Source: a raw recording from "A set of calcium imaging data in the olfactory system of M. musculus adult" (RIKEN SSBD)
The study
Two-photon GCaMP calcium imaging in living adult mice, from sensory neurons to mitral/tufted cells, comparing activity during nasal airflow and during odors at several dilutions.

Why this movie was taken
It is one trial of a concentration series with guaiacol and acetophenone. The mouse is tracheotomized, with artificial sniffing, one cycle per 0.6 s (inferred). Filmed are mitral/tufted cells of the olfactory bulb, probably their dendrites in glomeruli (inferred), with GCaMP3 (brighter when calcium rises). Odor: guaiacol 1:100, read from the file label. Stimulus times were not recorded; onset at about 55 s is an estimate from signal timing in sampled trials of the series; the end is unknown. Both panels show the same 509 x 24 µm strip, about 0.66 µm per displayed pixel. Top: fluorescence, lightly smoothed. Bottom: dF/F against the mean of 48-53 s, blurred by 4 µm: black no change, red +30%, yellow +80%, white +150% or more, blue -25%, cyan -50%. There are 207 frames, 0.106 s apart, each the mean of 3 scans, from 48.0 to 69.8 s of a 73 s recording. Motion and bleaching are not corrected; detector offset is not subtracted.

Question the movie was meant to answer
Does calcium in the strip change during the odor trial, and if so where, when and in which direction?

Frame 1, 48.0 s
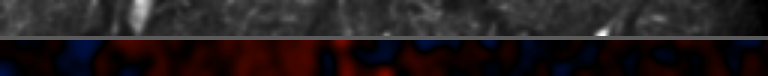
Mitral and tufted cells are the output neurons of the olfactory bulb. Each usually sends one apical dendrite into a single glomerulus, where axons of sensory neurons carrying the same odorant receptor excite it with glutamate. Periglomerular and other local interneurons inhibit the same circuit, so an odor can raise calcium in some glomeruli and lower it in others. Sensory neurons also respond to airflow itself, which gives the output cells a drive even in clean air; artificial sniffing holds that drive regular, so the trial can ask what guaiacol at 1:100 adds to it or takes away.

GCaMP3 here fills a fine, mottled neuropil, probably interwoven dendritic tufts, with two much brighter compact structures that may be strongly labelled dendrites or cell bodies. The estimated odor onset is about 7 s away, so this is the resting circuit. It is not silent or uniform: a stretch of about 150 µm beside the larger bright structure sits slightly above its own baseline mean, by roughly 3-8%, while the rest is patchy and near zero. This could be one airflow-driven or spontaneous depolarization shared by neighbouring tufts, but slight tissue movement or noise could contribute, and a single frame cannot show rhythm.

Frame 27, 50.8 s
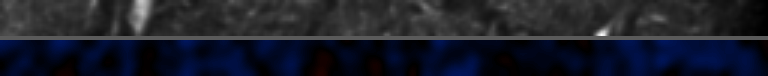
The resting circuit is pulsing with the artificial sniff. Calcium signal in the neuropil beside the larger bright structure crests at 48.5, 49.2, 49.8 and 50.3 s and dips between, by about 6% each way, so one crest follows each 0.6 s airflow cycle. The raised stretch in the first note is therefore one phase of this rhythm rather than a steadily active group of tufts.

Airflow alone probably drives it: sensory neurons sense the mechanical push of air as well as odor, and both their axons and the output cells are known to lock to sniffs without odor (PMC7378796). GCaMP3 releases calcium with a half-time of about 0.13 s at body temperature in vitro (PMC4630588), so it smooths such pulses without erasing them.

The pulse is shared by distant regions, but the tufts on the inner side of the smaller bright structure, toward the larger one, hardly join in, at about 1%. Sideways tissue movement stays below about 0.1 µm and does not follow the rhythm. Such a local absence is hard to explain by movement and fits glomeruli that differ in their sensitivity to airflow. An odor response would have to outlast or exceed this beat.

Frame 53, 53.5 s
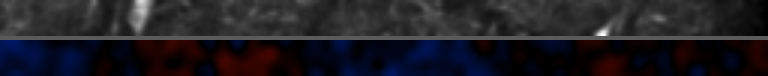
The output-cell dendrites keep following the airflow, with no sustained calcium change about 1.5 s before the estimated odor onset. GCaMP3 signal in the neuropil beside the larger bright structure crests at 51.0, 51.5, 52.1, 52.8 and 53.4 s, one beat per 0.6 s cycle, and stays within about 9% of its mean. No slower process is needed to explain the high and low moments.

Regions do not beat entirely together. The tufts on the outer side of the smaller bright structure crest about 50 ms after the neuropil beside the larger one, at two-thirds of its amplitude, while those on its inner side hardly pulse. At 53.5 s, for example, the leading neuropil is just above its mean while the far end is about 5% below. Glomeruli in other recordings also prefer different phases of the sniff (PMC7378796). Such steady local lags, with no matching sideways movement, make uneven tissue motion an unlikely cause.

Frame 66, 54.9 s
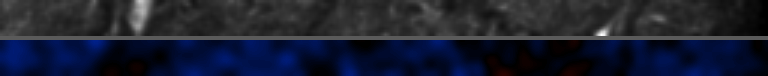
The output-cell dendrites have still not left their resting beat as the estimated odor onset arrives, so there is no sign yet of guaiacol exciting or inhibiting any glomerulus. GCaMP3 signal is below baseline along most of the strip at 53.7 s, up by about 5% around the larger bright structure at 53.9 s, up again at 54.6 s, then about 5-9% down along most of it at 54.9 s.

The crests at 53.9 and 54.6 s keep to the 0.6 s airflow cycle, and the low moment at 54.9 s is simply the next trough. Its fall over about 0.3 s is within reach of calcium clearance and GCaMP3 for so small a change, so tissue movement need not be invoked. The neuropil beside the larger structure falls with its neighbours because a lag of tens of milliseconds is shorter than one frame. The tufts on the inner side of the smaller bright structure stay flat through all of this.

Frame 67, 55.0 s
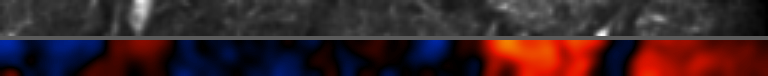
The output-cell dendrites make their first clear departure from rest: within about 0.1 s, GCaMP3 signal rises in two neighbouring territories flanking the smaller bright structure, to about 35% on its inner side and 20% on its outer side. The first spans about 70 µm and the second about 85 µm including a weaker margin, within the usual size of a glomerulus, with abrupt borders and a gap of about 20 µm near or slightly below baseline. They are therefore probably two glomeruli, whose tufts are excited together by sensory axons as the first sniff carries guaiacol in.

The fine dendritic texture brightens in place. The first territory had barely pulsed with airflow and the second by only about 4%, so neither the resting beat nor tissue movement explains the jump. So fast a rise suggests a strong, synchronous burst of input, given GCaMP3's own slow response.

Elsewhere the neuropil stays within its resting range, slightly up around the larger bright structure and mostly slightly down otherwise, so no inhibition is evident. Whether the response lasts beyond one sniff remains to be seen.

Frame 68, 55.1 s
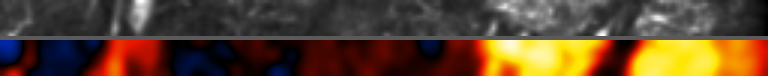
The tufts in the two responding territories are still being driven hard: GCaMP3 signal climbs in 0.1 s to about 90% above baseline on average in both, with hot spots above 130% in the first. This is still within one 0.6 s airflow cycle, so calcium is probably entering through voltage-gated channels and glutamate receptors faster than it is cleared, while GCaMP3 itself lags. The gap beside the smaller bright structure reaches only slightly above baseline, supporting separate glomeruli rather than one spreading signal.

The outer third of the second territory responds less, about 40-60%, across a fairly sharp step about 55 µm in. It could be a second compartment, or dim tissue of the same glomerulus in which unsubtracted detector offset understates dF/F.

At the larger bright structure signal rises to about 20%, and in a thin process beside it to about 40%, well beyond their resting beat of 2-3%, perhaps a weaker response. The far end stays about 5% low at a moment when its airflow beat should be cresting, which may be a first hint of suppression there. The neuropil between these sites is near baseline.

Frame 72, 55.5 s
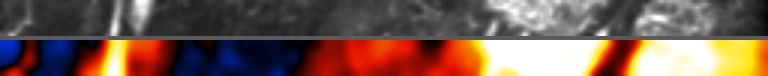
Guaiacol is now recruiting a wider, graded set of output-cell dendrites. The two strongly driven territories rise fastest until about 55.2 s. The first then reaches the +150% limit of the scale across most of its area, hiding its peak, while the second slows near 130-150%. The outer part of the second reaches less, about 80-100%.

A separate stretch of neuropil, about 120 µm long, joins at 55.1-55.2 s but reaches only about 30-50%, probably because its sensory axons are less sensitive to guaiacol. Scattered light may add signal beside the strong territory. Near the larger bright structure, the main responder is a thin neighbouring process, probably a dendrite, reaching about 100-150% by brightening sharply in place. At the far end another fine process brightens more weakly.

The neuropil between these sites and the rest of the far end do the opposite. The airflow beat due at about 55.1 s is reduced to about 2% between the sites and missing at the far end, and both then stay about 3-7% below baseline. The first sniff of guaiacol may already be suppressing them, perhaps through local interneurons, but one missed beat cannot establish that.

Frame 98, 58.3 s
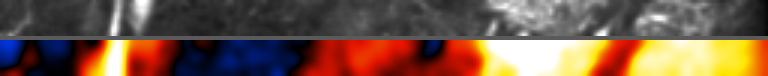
The output-cell dendrites hold their guaiacol response through four to five airflow cycles, so it is a sustained state rather than one sniff's burst, and the odor is still being sampled sniff by sniff. The first territory's core stays at the +150% limit, while its side nearest the gap pulses by about 20% per sniff and sags from about 135% to 110%. The second also touches the limit at each sniff from 55.7 to 57.4 s, then reads about 120% in the trough at 58.3 s; its outer part crests near 120% at 56.4 s and eases to about 80%, pulsing in step with it. This partial sag is probably sensory adaptation or feedback inhibition of axon terminals; full odor removal should bring a deeper fall. The thin process stays near 140%, and the weak stretch eases only slightly, to near 30%.

Between the sites the neuropil has lost most of its airflow rhythm, from about 6% to 2%, around a mean about 5% down; much of the far end has gone almost flat at 4-9% down. Airflow itself has not failed, because the strong glomeruli still pulse with it. The odor is therefore probably suppressing these tufts, most simply through local interneurons, though guaiacol could also blunt their sensory neurons directly.

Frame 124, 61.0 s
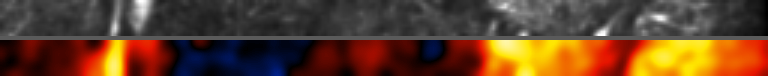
The guaiacol response is coming apart, with different dendrites losing calcium in different ways. The second strong territory runs down sniff by sniff: its crests fall from about 147% at 58.1 s to 134, 123, 104 and 87% by 60.4 s, with swings of 30-40% on each, and it bottoms near 47% at 60.9 s. Its outer part declines in step, to about 30%. The first territory and the thin process lose little over the same sniffs, so this is probably adaptation of the second glomerulus's sensory axons or inhibition within it rather than loss of odor. Habituation to long odor pulses has been traced mainly to sensory neurons in other mice (PMC4585128).

Then the first territory drops from about 125% at 60.6 s to 70% at 61.0 s, the thin process from about 125% to 87%, and the weak stretch from about 20% to 12%. At 61.0 s the far end jumps from about 5% below baseline to as much as 9% above, its first airflow beat since the response began. Excitation and suppression ending together, six seconds after they began, suggest that the odor is clearing.

The neuropil between the sites still lies about 5% down with little rhythm, so its suppression outlasts the far end's.

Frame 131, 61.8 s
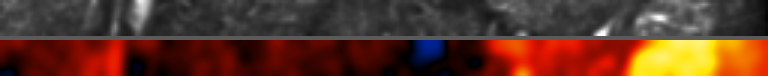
The guaiacol response now splits by glomerulus: the first strong territory and the thin process shed most of their remaining calcium while the second territory is driven again. The first gives one last small beat, to about 78% at 61.2 s, then falls to about 30% by 61.8 s; the thin process falls from 87% to about 28% and the weak stretch to about 5%. Falls lasting about half a second fit calcium clearance and GCaMP3 decay after input drops, probably as odor clears.

The second territory instead dips to about 56% at 61.4 s and rises to about 93% by 61.8 s, its outer part from about 32% to 52%. This crest is higher than the last one before the others fell. Its sensory axons may be recovering from adaptation as the odor thins, or inhibition from its neighbours may be lifting.

The neuropil between the sites stays about 5-7% down until 61.5 s, then rises to about 10% above baseline at 61.8 s, its first full airflow beat since the response began, one cycle after the far end's. Its return alongside the falling excitation supports odor-linked suppression that is now being released.

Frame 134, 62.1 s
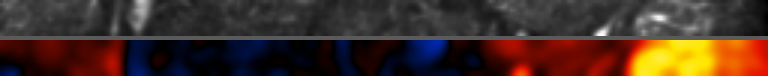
The first strong territory is nearly back to rest while the second stays active, so odor-evoked excitation is now mostly confined to one glomerulus. In the first, GCaMP3 signal falls steadily from about 30% to 15% above baseline. Its brighter edge and a small process there decline more slowly. A smooth decay like this fits residual calcium being cleared and GCaMP3 relaxing after most synaptic drive has gone. The second territory dips to about 68% at 62.0 s and turns up to about 78% at 62.1 s, the trough of its sniff-locked swing. Its tufts therefore probably still receive input with each sniff, perhaps from sensory axons sensitive to lingering guaiacol.

The neuropil between the sites falls from about 9% above baseline to 1% below. This is the downstroke of its airflow rhythm, which had been nearly flat during the odor, and it now bottoms at the resting mean rather than 5-7% under it. That fits renewed release from suppression. A shared downstroke may slightly exaggerate the first territory's fall, but cannot explain its steady loss since 61.2 s.

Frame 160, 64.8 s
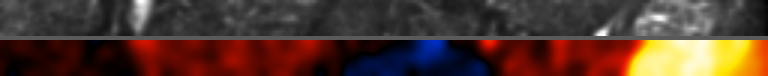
The second strong territory is being driven afresh, sniff by sniff, rather than slowly decaying. Its GCaMP3 crests climb from about 112% at 62.3 s to 120, 126, 132 and 135% at 64.7 s, with a swing of about 30% on each, and its outer part rises in step to crests near 85%. Before the odor this glomerulus crested about 50 ms after the neuropil beside the larger bright structure; now it crests some 40-80 ms before it. Excitatory odor responses are known to advance in the sniff cycle in putative mitral cells (PMC7378796), so lingering guaiacol is probably still driving it. In a 1:8100 trial of the same strip it neither ran down nor rebounded, which favours recovery of over-driven axons as the odor thins; release from inhibition is also possible.

The suppressed neuropil rebounds too. Between the sites the airflow rhythm is back and stronger than at rest, cresting near 15% with troughs near baseline, so its mean sits about 8% up. Release from inhibition could overshoot in this way.

The first territory stays only about 10% up. The former weak responder lies about 3% low with hardly any rhythm, and one patch in it about 10% low.

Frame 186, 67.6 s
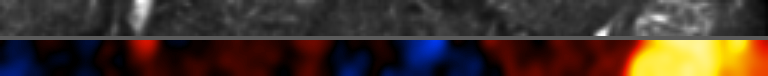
The second strong glomerulus is now past the crest of its rebound but still strongly active, more than 12 s after responses began. Its GCaMP3 crests hold near 131% at 65.2 and 65.9 s, then shrink with each sniff to about 113% by 67.6 s; its outer part eases to roughly 60-70%. A fall this shallow is too slow for GCaMP3 decay alone, and the continued pulse of about 20-30% per sniff suggests that its sensory axons still deliver waning odor drive.

The first territory stays only about 5-14% up, so the excitation remains largely glomerulus-specific.

Beside the larger bright structure, the neuropil crests near 12-14% at 66.0, 66.5 and 67.1 s, so its enlarged airflow rhythm continues. The beat near 65.4 s fails there while the far end's is its largest; it follows a brief sideways jolt of about half a micrometre at 65.0 s, so movement may explain that one lapse.

Within the former weak stretch, one patch of about 15-25 µm stays about 10% down, up to 20% at its centre, while its flanks lie only about 3% low. It had already sagged about 5% before the odor, so slow drift of a process out of focus is as likely as local suppression.

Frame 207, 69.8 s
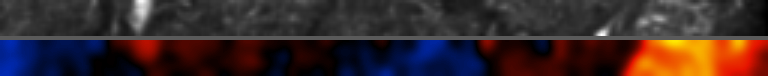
The second strong glomerulus is now losing its prolonged excitation. Its GCaMP3 crests shrink from about 113% at 67.7 s to 108, 98 and 86% at 69.5 s, and the last frame, about 56% with the outer part near 38%, catches the falling phase of a sniff rather than a sudden loss. The steady shrinkage suggests that sensory drive is waning; the recording stops before full recovery can be seen.

Beside the larger bright structure, the neuropil keeps its enlarged airflow rhythm, cresting at 15-18% at 68.3, 68.9 and 69.5 s. The first territory stays only about 5-14% up. The far end drifts a few per cent below baseline and the low patch remains about 10% down. The bright structure itself sits about 15% up, so general bleaching cannot explain the falls, but focus drift could.

Over the trial, guaiacol probably excited at least two glomeruli strongly, with distinct time courses and one late rebound. It also nearly silenced the airflow rhythm of tufts elsewhere, which came back stronger between the sites once the odor response ended: small in mean calcium, but clear in rhythm.

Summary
Mitral and tufted cells receive sensory axons in glomeruli, while local interneurons restrain them. From 48.0 to 54.9 s, their GCaMP3 signal pulsed with the 0.6 s airflow, by about 6% in some neuropil and hardly at all in other tufts, so airflow drive differs between glomeruli. At 55.0 s, two neighbouring territories, probably glomeruli, brightened together; by 55.5 s they were near +150%. A thin process and a weaker stretch joined them. Much of the other neuropil did the opposite: its mean fell only about 5%, but its airflow rhythm nearly vanished.

The responses then separated. The second territory ran down sniff by sniff, from about 147% at 58.1 s to 87% at 60.4 s, while the first held. From about 60.7 s the first, the thin process and the weak stretch fell, and the first was nearly at rest by 62.1 s. The airflow rhythm returned at the far end at 61.0 s and between the sites at 61.8 s, where it was then stronger than at rest. The second territory rebounded to crests near 135% at 64.7 s and was still 56% up at 69.8 s. The output cells thus probably changed from a broad odor response, with suppression around it, to one dominated by a single glomerulus.

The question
Yes: calcium changes, and the movie answers this clearly for increases, and for suppression mainly through rhythm. The 54.9 s frame shows resting tissue. Signal rises from 55.0 s in two adjacent territories, a distant thin process and a weaker stretch of neuropil, as the 58.3 s frame shows. By 62.1 s the increase is mainly in the second territory, where it persists at 69.8 s. Decreases between the sites and at the far end are small, about 5-10%, but the airflow beat there shrinks from about 6% to 2% and from about 5% to under 1% during the response and recovers after it. The strong glomeruli keep pulsing throughout, so airflow had not stopped, and three other odor trials of this strip show the same sequence. The nearly simultaneous end of excitation and suppression puts odor clearance at about 61 s, but without recorded valve times this remains an inference. Slow drifts late in the trial could be focus.

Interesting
1. The second territory ran down during the odor and rebounded after its neighbour fell. Its sniff pulses continued, earlier in the cycle than before the odor, so lingering guaiacol probably drove it. At 1:8100 it stayed high and did not rebound, which favours over-driven sensory axons recovering as odor thinned; release from inhibition is also possible. The rebound is certain in this trial, its cause is not. Repeat trials with recorded odor concentration, axonal calcium imaging and local GABA-receptor block would separate these.

2. Guaiacol almost erased the airflow rhythm in neighbouring tufts, and between the sites it then came back larger than before. Lateral inhibition with an overshoot on release would do this, but the odor could also blunt the airflow response of the sensory neurons. The loss is fairly certain, the mechanism a guess. Imaging sensory axons in the same glomeruli would show whether their rhythm survives.

3. The thin process, about 300 µm away, rose and fell approximately with the first territory here. It is probably not a dendrite of that glomerulus, because with acetophenone at 1:100 it kept rising while the first territory fell. It may belong to another glomerulus with overlapping tuning. Confidence is moderate. Tracing it in a volume, or photoactivating a label in the glomerulus, would test this.

